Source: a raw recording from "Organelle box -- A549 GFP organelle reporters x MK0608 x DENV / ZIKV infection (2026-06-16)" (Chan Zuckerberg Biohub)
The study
Live A549 human lung adenocarcinoma cells carrying one GFP organelle marker and one mCherry virus reporter are filmed with or without dengue or Zika virus, in MK-0608 (an inhibitor of viral genome replication) or its solvent DMSO.

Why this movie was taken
It is one of 16 fields of the Zika virus plus DMSO well (C4); companion wells with this marker are Zika plus MK-0608 30 µM, and uninfected with either. It was not chosen for what it shows. Top left: GFP-SEC61B (endoplasmic reticulum). Top right: label-free phase, one plane. Bottom left: mCherry pAL17, a ZIKV translocation sensor; from general knowledge, such sensors are anchored in the ER and are designed to enter the nucleus once cut by viral protease. Bottom right: merge, GFP green, mCherry magenta. Spinning-disk confocal; 0.353 µm per pixel. Four frames, at 0, 6, 12 and 18 h after the first; filming began a few hours after virus was added, dose not given. GFP is a maximum projection that may not span the whole cell depth. Gamma 0.7, fixed contrast; bright parts can saturate. No bleaching, drift or focus correction. Cells can move, divide or detach unseen between frames.

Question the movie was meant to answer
Do the ER marker, the reporter's location and the cells' appearance change over 18 h in virus-exposed, vehicle-treated cells, and if so when and in which cells?

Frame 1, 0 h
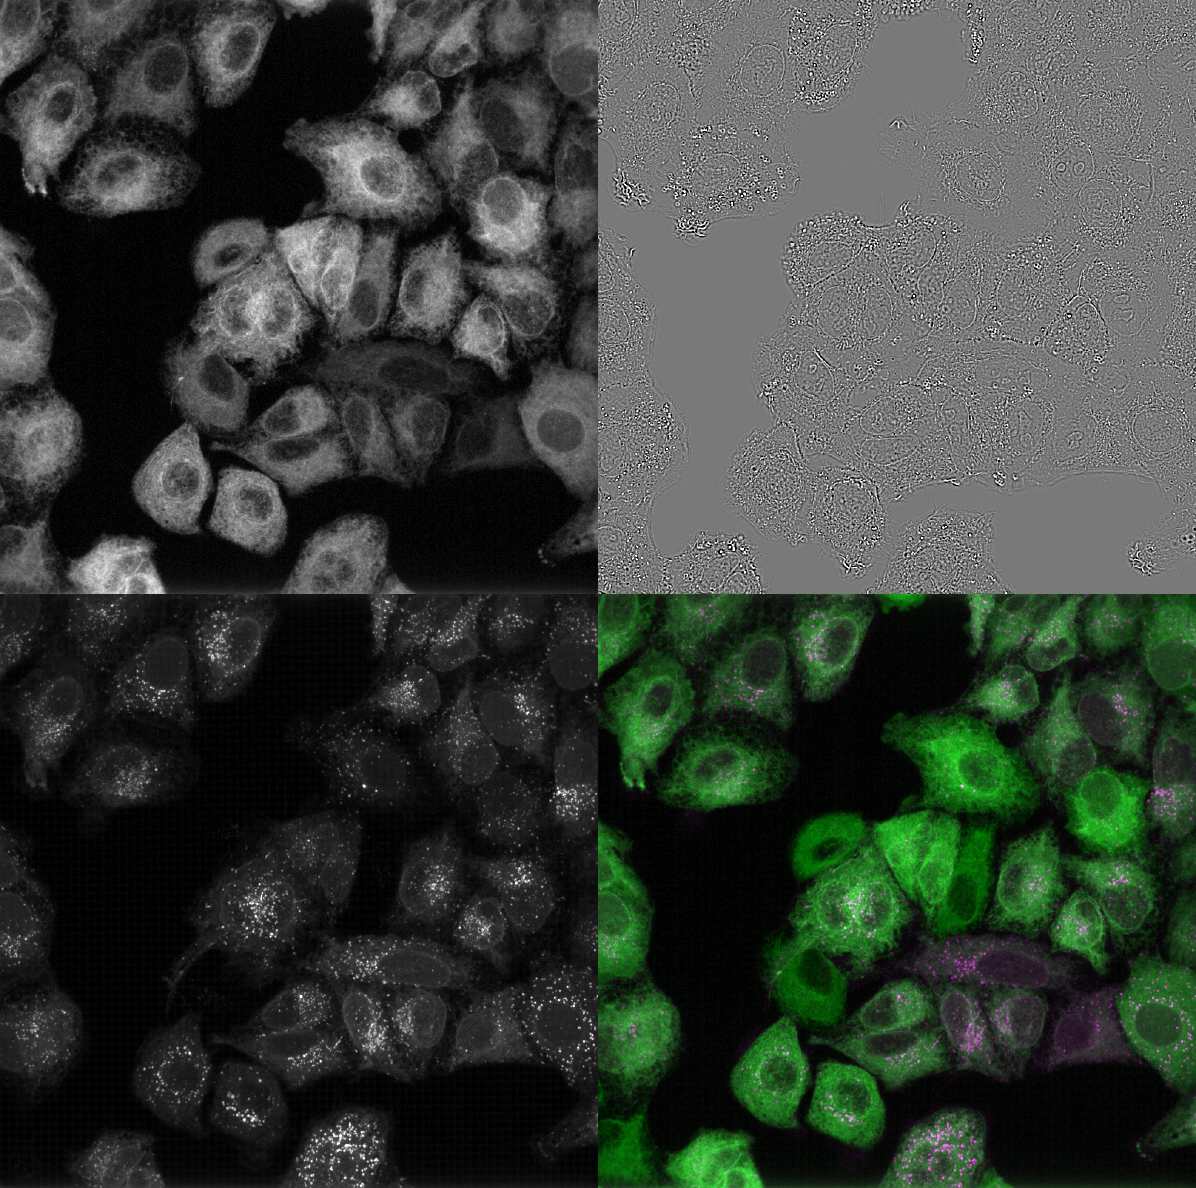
These A549 lung epithelial cells carry two readouts of one organelle, the ER, where Zika virus translates its polyprotein and, as known from other work, folds membrane into replication compartments. GFP-SEC61B, a subunit of the translocon that threads new proteins into the ER, marks the ER membrane and the nuclear envelope continuous with it. The mCherry sensor should stay tethered to the ER until viral NS2B-NS3 protease cuts it and frees mCherry to enter the nucleus. DMSO leaves the viral polymerase unblocked, so this well asks when, and in which cells, replication becomes visible.

At this point the cells look largely undisturbed. They lie spread in adherent islands, and their ER forms mostly smooth nuclear rims, a dense perinuclear mass and a lacy network at thin margins. A few cells already have folded nuclei or several rimmed nuclear compartments, as do uninfected cells in companion wells, so irregular nuclei are not by themselves a sign of virus. SEC61B brightness differs greatly between neighbours, probably through unequal transgene expression. The sensor gives a faint cytoplasmic haze plus bright, often juxtanuclear puncta, probably mCherry collecting in lysosomes or aggregates. No nucleus clearly stands out above its cytoplasm, although a few carry a comparable faint signal, so obvious cleavage is not evident. Some cells show almost no sensor and could be infected without reporting it. Entry or early translation may already be under way, invisible to these markers.

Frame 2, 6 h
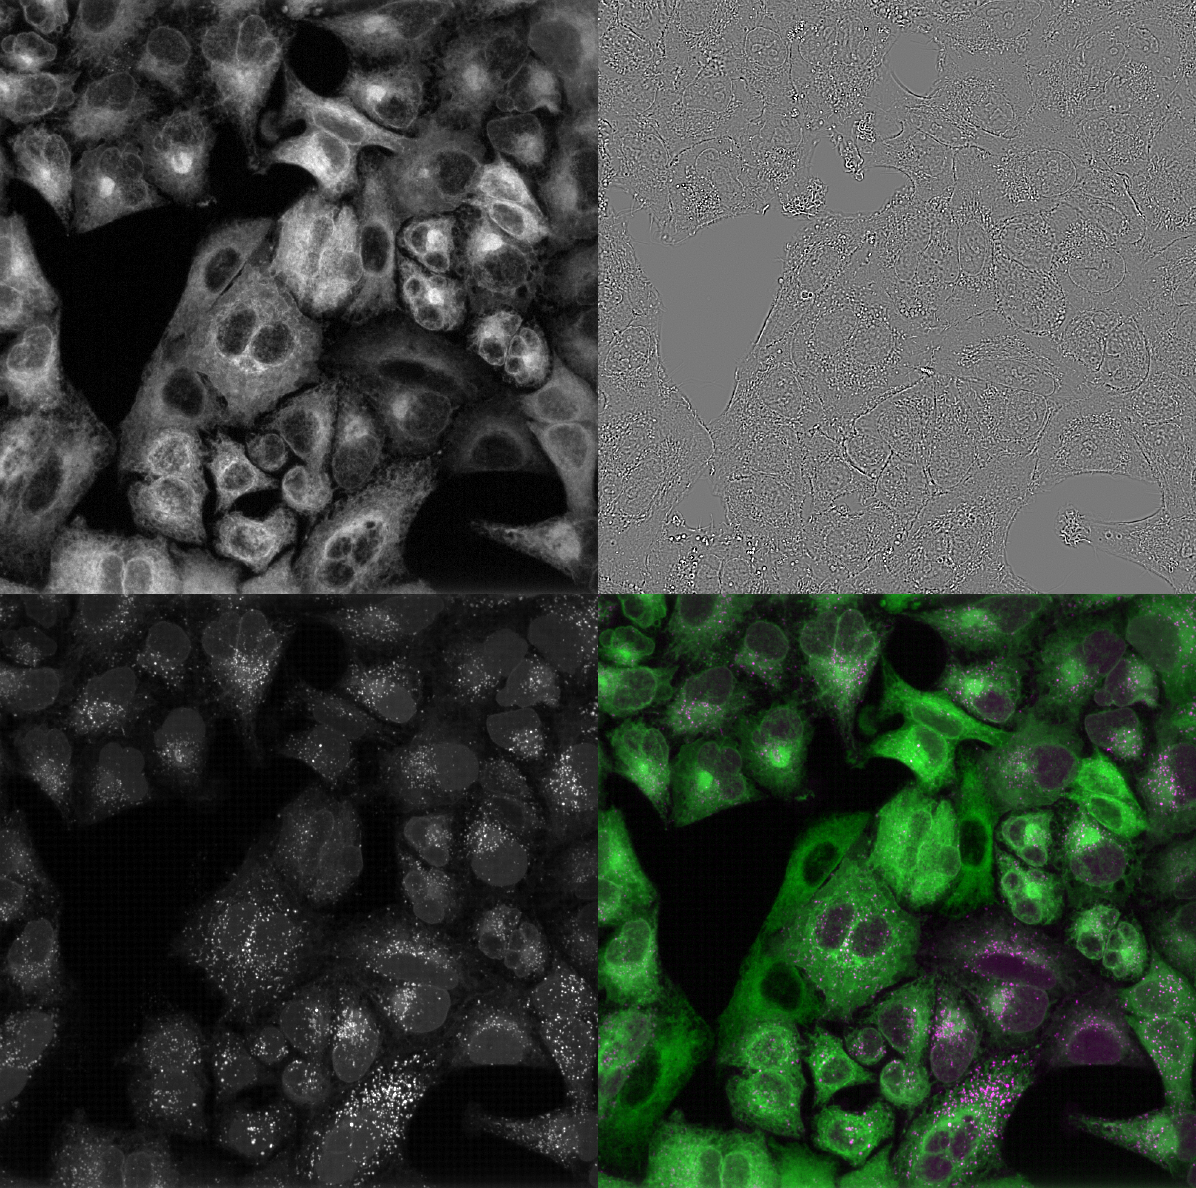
Zika infection has probably moved into active viral protein production in many of these cells. The sensor now fills numerous nuclei, several brighter than the cytoplasm around them, as expected if NS2B-NS3 has cut its ER tether. The typical nuclear-to-cytoplasmic ratio has risen from a little above 1 to about 2, while nuclei in an uninfected companion field stay near 1. The puncta persist and are as common in uninfected cells, so they do not report cleavage.

In many of the same cells, SEC61B has gathered into a compact juxtanuclear mass, and some nuclei bend or bulge around it. Uninfected cells form almost none of these. In other Zika-infected cells, dense perinuclear ER clusters of this kind hold viral nonstructural proteins and double-stranded RNA (PMC10754076); they are the likely identity here, though SEC61B cannot show viral contents. A few cells hold several rounded, rimmed compartments, some containing sensor, probably nuclear lobes or micronuclei. At least one such cell had them at 0 h, so they need not come from infection.

The response is uneven. Some cells show nuclear sensor without an obvious ER mass, while several sensor-poor cells keep smooth ER and oval nuclei, perhaps uninfected or at an earlier stage. The cells have spread into the open spaces between islands, as uninfected cells also do, and most remain attached, so ER remodelling precedes any widespread death.

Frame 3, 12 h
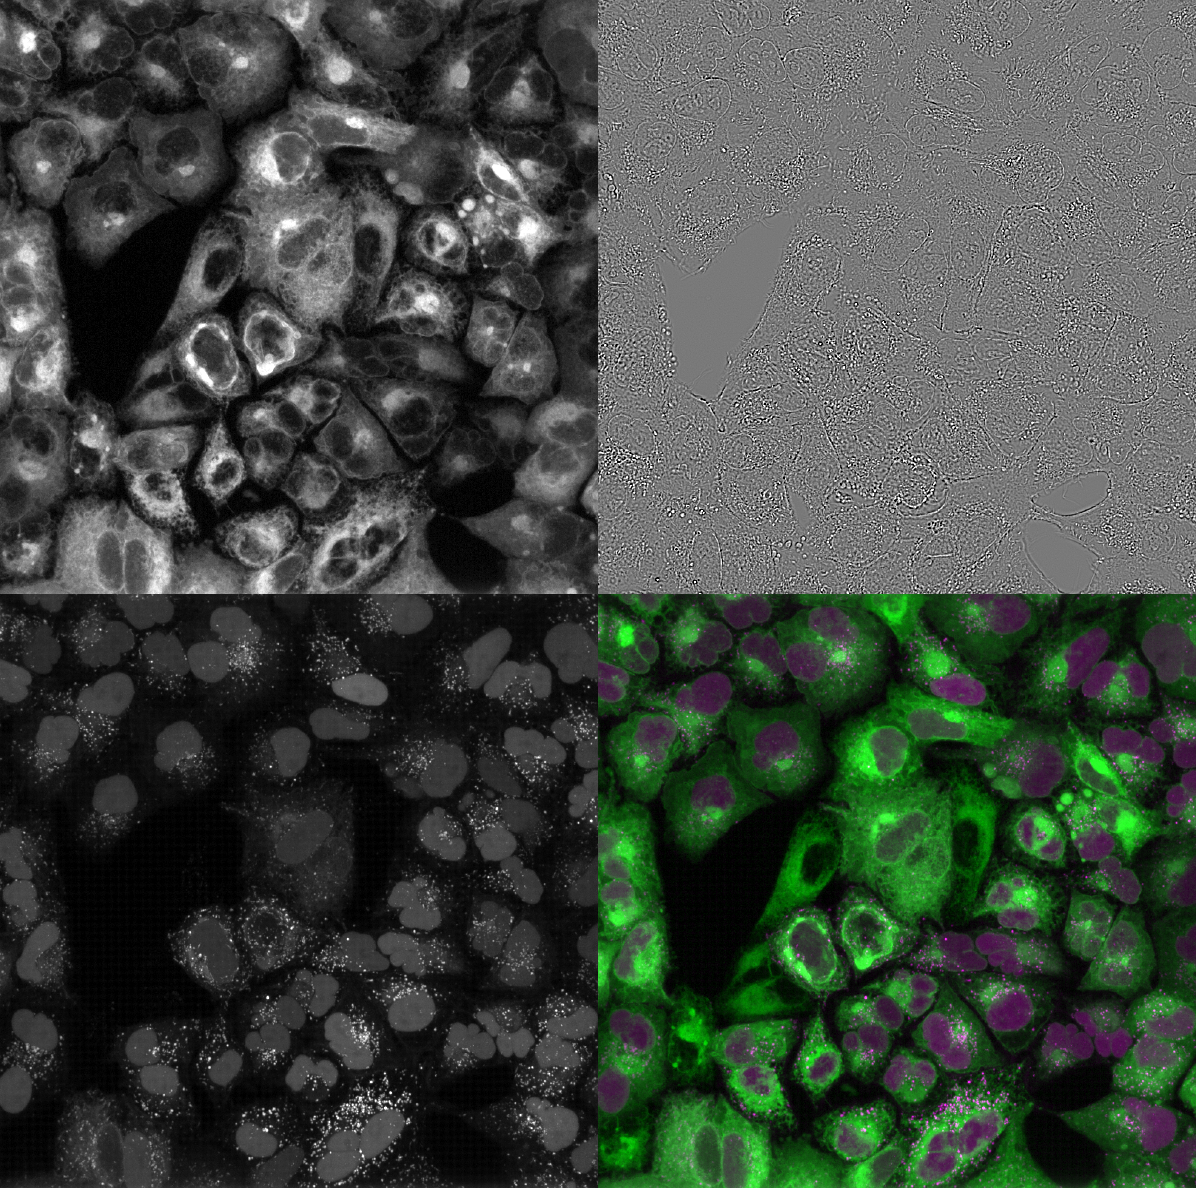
Viral protease activity has probably spread through most sensor-expressing cells: mCherry now fills their nuclei about 1.8 times as strongly as at 6 h, and the haze around many of them is fainter, as if the tethered pool were being used up. Cleaved mCherry probably builds up in nuclei, so its level reflects accumulated cleavage rather than current protease activity. The rounded compartments in multilobed cells also fill, supporting their identity as nuclear lobes or micronuclei.

ER remodelling has spread too. Compact, bright SEC61B masses now cover about twice the share of cell area they did at 6 h. Of the two large nuclei at the centre, whose surrounding ER was diffuse at 6 h, one now has an ER mass beside it and has filled with mCherry, while the other still blends with its surroundings. Two neighbouring cells lie where a large binucleate cell lay at 6 h and may be its daughters. Both carry thick perinuclear ER collars, yet one has only modest nuclear sensor and the other has a nucleus darker than its cytoplasm, so the two responses are not locked together. Uninfected companion fields at this time show neither ER masses nor nuclear filling, which ties both to infection.

A few cells hold rounded SEC61B-rich bodies, probably fragmented ER or blebs from stressed or dying cells. Most stay attached, and cells have narrowed the gaps further. Sensor-poor cells with smooth ER persist, but their infection status remains unreadable.

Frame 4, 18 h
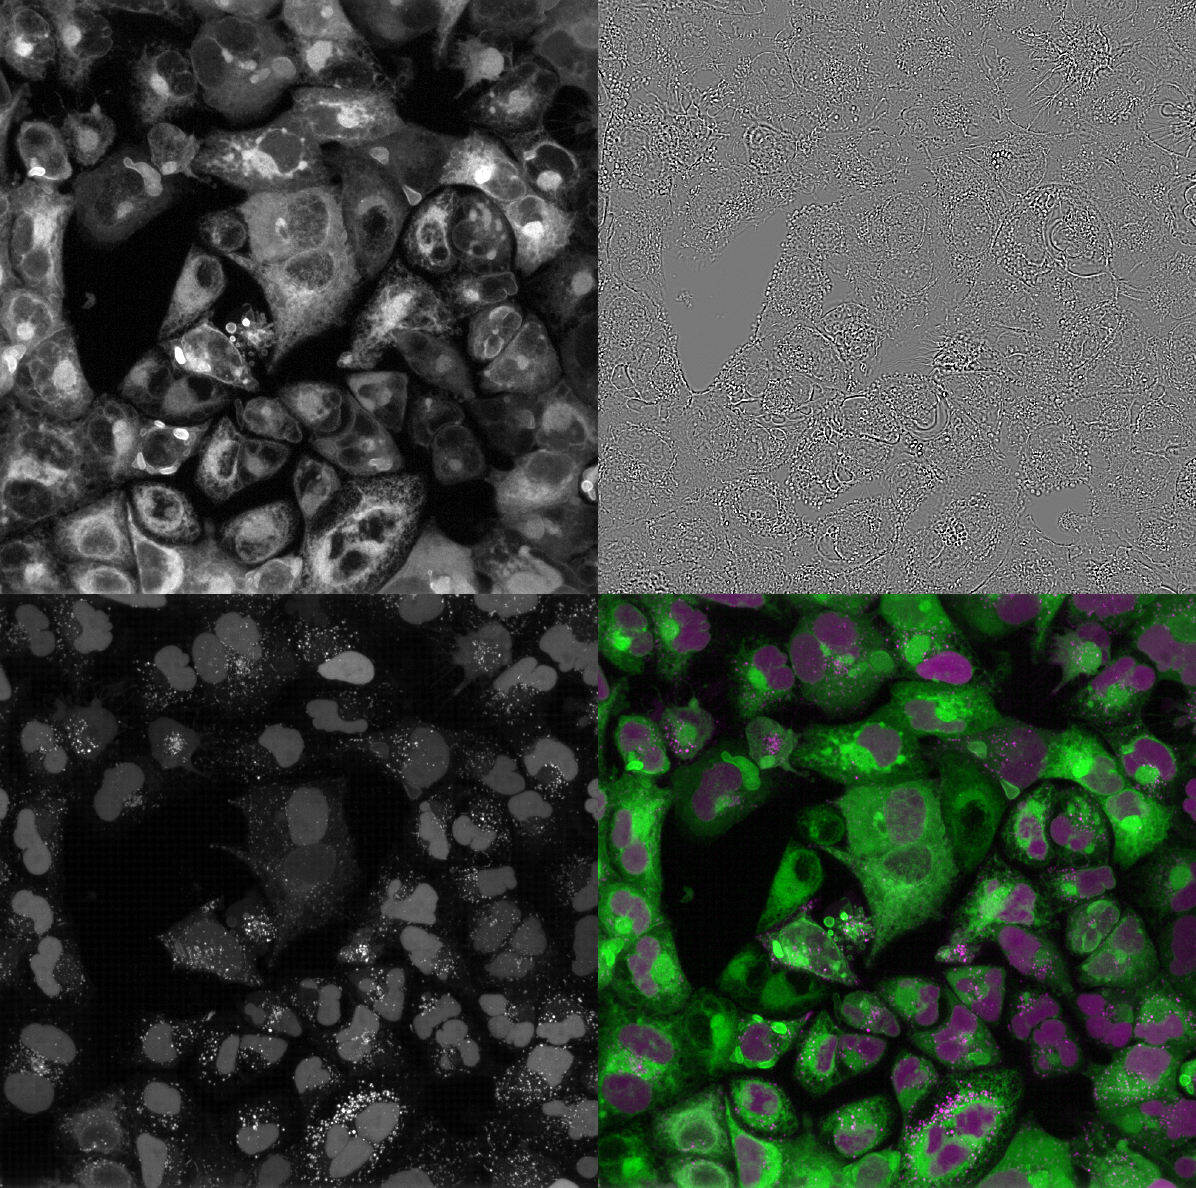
Some infected cells have probably moved from ER remodelling to cytopathic injury. Roughly eight of about sixty shrink, round up or retract, and phase shows collapsed bodies held by radiating retraction fibres. ER-poor spaces widen around them, although fully bare substrate does not increase. Where the two ER-collared cells sat at 12 h, there is now an angular cell and a fragmenting body shedding SEC61B-rimmed vesicles. These are probably the same pair, though six hours went unseen.

Intensely SEC61B-rich, flattened or rod-like bodies now lie at the edges of several cells. They are probably compacted ER or ER-filled blebs. Juxtanuclear ER masses persist in many others but occupy no more of the cell area than at 12 h.

Nuclear sensor keeps rising, by about 30% in the typical nucleus, so cleavage product is probably still accumulating, though more slowly than between 6 and 12 h. Of the two large central nuclei, the one already filled at 12 h has brightened further, and the other remains close to its surroundings; a boundary in the SEC61B signal suggests two adjoining cells, only one clearly cleaving. Two cells near the lower edge still exclude sensor from their nuclei and keep smooth ER. In several collapsed cells mCherry spreads across the cell, perhaps through nuclear leakage or rounding, so sensor location misleads there.

Some sensor-poor cells keep smooth ER, but others carry dense ER masses, so a missing sensor does not mean a missing response. Uninfected companion fields are nearly confluent at this time without such collapse, which makes Zika the likely cause of the injury.

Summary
Zika virus makes and processes its proteins at the ER. SEC61B reports how that membrane is arranged, and the sensor probably reports when viral protease cuts its tether and frees mCherry to enter nuclei. At 0 h the ER is a lacy network with mostly smooth nuclear rims, and no nucleus clearly stands out in the sensor channel. By 6 h many cells have gathered ER into a compact juxtanuclear mass, often with an indented nucleus, and nuclear mCherry has risen modestly. By 12 h mCherry fills most reporting nuclei and the ER masses cover about twice as much of the cell area. At 18 h nuclear mCherry has risen by roughly another 30%, the ER masses have levelled off, and some cells shrink, retract or fragment or carry dense SEC61B-rich bodies. The likely sequence is viral protein production with ER remodelling, then accumulating cleavage product, then injury in a subset. Most cells remain attached, and a few keep nearly normal ER throughout.

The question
The movie answers the descriptive question clearly, and companion fields support a causal reading. All three features change. ER masses and the first nuclear sensor appear between 0 and 6 h, so six-hour sampling cannot order them. The sensor's largest nuclear gain comes between 6 and 12 h, with a smaller gain to 18 h, and overt collapse is clearest at 18 h. Most sensor-expressing cells respond. Exceptions include one of two adjoining large central nuclei and two cells near the lower edge at 18 h; sensor-poor cells cannot be scored for cleavage. The uninfected fields examined, with or without MK-0608, form almost no ER masses and show no general nuclear filling over 18 h, so both changes require virus. In one Zika plus MK-0608 field both appear later and more weakly, mostly between 12 and 18 h. Genome replication probably speeds the response, but the drug delayed rather than abolished it there. Moving cells and unseen divisions limit single-cell tracking.

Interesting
1. Many nuclei are lobed or accompanied by micronucleus-like compartments. A few are so at 0 h, and uninfected cells show them too, so part is a baseline trait of these cells. Indentation around the ER masses is probably added by infection. Filming every 10 minutes with a histone marker, in infected and uninfected cells, would separate pressure from faulty mitosis.

2. Several sensor-poor cells beside the central gap keep smooth ER to 18 h. They may have escaped infection or resist it. The sensor alone does not cause ER masses, since uninfected sensor-bearing cells lack them, and some sensor-poor cells here do form masses while a few sensor-bearing ones keep smooth ER. Staining for NS3 or double-stranded RNA after filming would show which cells are infected.

3. Two neighbours with thick ER collars at 12 h, one with modest nuclear sensor and one with a sensor-dark nucleus, probably become the collapsed, fragmenting pair at 18 h. A collar may mark ER stress leading to death rather than advanced replication. My confidence is low. Frequent imaging with a caspase, membrane-integrity or ER-stress reporter would show whether collars predict death.

